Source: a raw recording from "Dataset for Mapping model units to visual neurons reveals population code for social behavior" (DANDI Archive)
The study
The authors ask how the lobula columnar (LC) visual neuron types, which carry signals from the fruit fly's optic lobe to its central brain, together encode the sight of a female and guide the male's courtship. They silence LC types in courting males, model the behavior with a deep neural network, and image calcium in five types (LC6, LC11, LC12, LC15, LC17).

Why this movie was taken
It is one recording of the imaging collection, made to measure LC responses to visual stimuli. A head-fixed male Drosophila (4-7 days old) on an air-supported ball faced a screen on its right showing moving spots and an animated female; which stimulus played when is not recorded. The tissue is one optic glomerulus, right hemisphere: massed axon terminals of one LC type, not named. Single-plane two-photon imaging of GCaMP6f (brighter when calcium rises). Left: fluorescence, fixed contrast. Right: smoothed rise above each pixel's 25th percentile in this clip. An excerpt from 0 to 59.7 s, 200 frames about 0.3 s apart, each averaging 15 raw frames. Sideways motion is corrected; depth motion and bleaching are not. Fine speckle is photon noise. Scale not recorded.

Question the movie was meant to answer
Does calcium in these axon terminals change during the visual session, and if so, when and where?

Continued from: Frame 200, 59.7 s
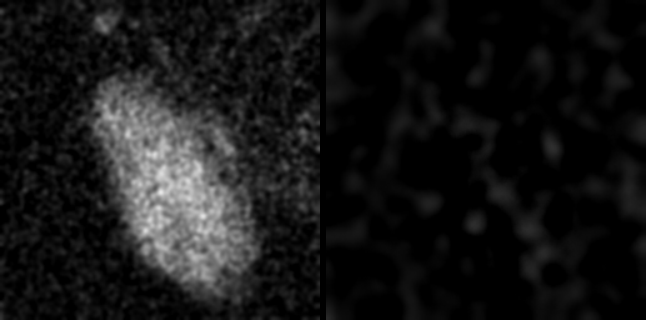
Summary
Each LC neuron samples a patch of visual space and sends its axon to this glomerulus, where the terminals pool signals onto central-brain partners. Depolarization opens calcium channels, calcium triggers transmitter release, and GCaMP6f brightens. The terminals began about 20% above their low level, fell to it by 1.5–4 s and stayed quiet until 7.5 s. Brief, largely glomerulus-wide elevations of 22–32% then peaked at 7.8, 9.3 and 10.8 s, with others at 15.6, 17.4, 19.2–19.5 and 22.5 s. The largest rises, 32–38% averaged over the glomerulus, came at 27.6, 35.4–35.7 and 36.9–37.2 s, with smaller ones at 28.8, 33.3, 37.8 and 40.8 s. From 42 to 53 s the terminals were mostly low, with one rise of about 14% at 49.2 s. Moderate elevations returned at 54.6 and 57.3 s, and the signal ended near its floor. Many rises completed within 0.3 s and roughly halved in each following 0.3 s, as expected of shared drive followed by calcium clearance. The floor did not drift, so bleaching was negligible. Tissue movement accompanied several episodes and spoiled the narrow end at 29.1–29.4 and 33.6–33.9 s.

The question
The movie answers in part. Calcium in these terminals very probably does change. The best evidence is at 35.4–36.3 s, where intense patches recur in consecutive frames and then decay gradually. The rises at 7.8, 15.6, 40.8 and 49.2 s came with no brightening of neighbouring processes, and at 27.6 s the process was already in view before a rise of about 38%. Conversely, a process came into view at 48.0–48.3 s, and a bright spot stayed in view at 55.2–55.5 s, with the terminals low or dimming, so such movement alone does not make them bright. The episodes at 10.8, 19.2 and 22.5 s are less secure, because processes brightened with or just before them. The field-wide darkening near 9–10 s is not neural. Most rises span the whole neuropil, unevenly, without resolvable spread. Whether vision triggered them cannot be determined without stimulus timing.

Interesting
1. The rises come in clusters without a fixed rhythm. Several gaps are 1.2–1.5 s (7.8, 9.3 and 10.8 s; 27.6 and 28.8 s; 35.4 and 36.9 s), but others run from 0.9 to more than 8 s, and short gaps are not clearly commoner than chance. Stimulus sequences, behavioural bouts or circuit dynamics could set the clusters. Confidence in clustering is moderate, in a rhythm low. Aligning full-rate traces with stimulus and ball records, including blank-screen trials, would test it.

2. The narrow end often gained proportionally most (9.3, 10.8, 19.2, 54.6 and 57.3 s), yet at 36.9 s it lagged behind the middle. Different axons or branches may be recruited, perhaps retaining some spatial information, although stochastic labelling found no detectable retinal map in most glomeruli [PMC5293491]. Confidence is low, because this end is also the part that slips out of the plane. Volumetric imaging with a calcium-insensitive red marker, while spots appear at different positions, would separate these.

3. Neighbouring processes came into view with some rises (8.7, 10.5, 17.4, 19.2 and 22.5 s) but not with others. Movement may merely shift tissue, or behaviour may change LC output. In other flies, walking reduced responses of LC11, LC12 and LC15 glomeruli but not significantly those of LC6 or LC17 [PMC9651947], so a motor signal need not raise calcium. The partial association is fairly secure, a motor effect speculative. Tracking walking and proboscis movements in darkness, with the same red reference, would test it.

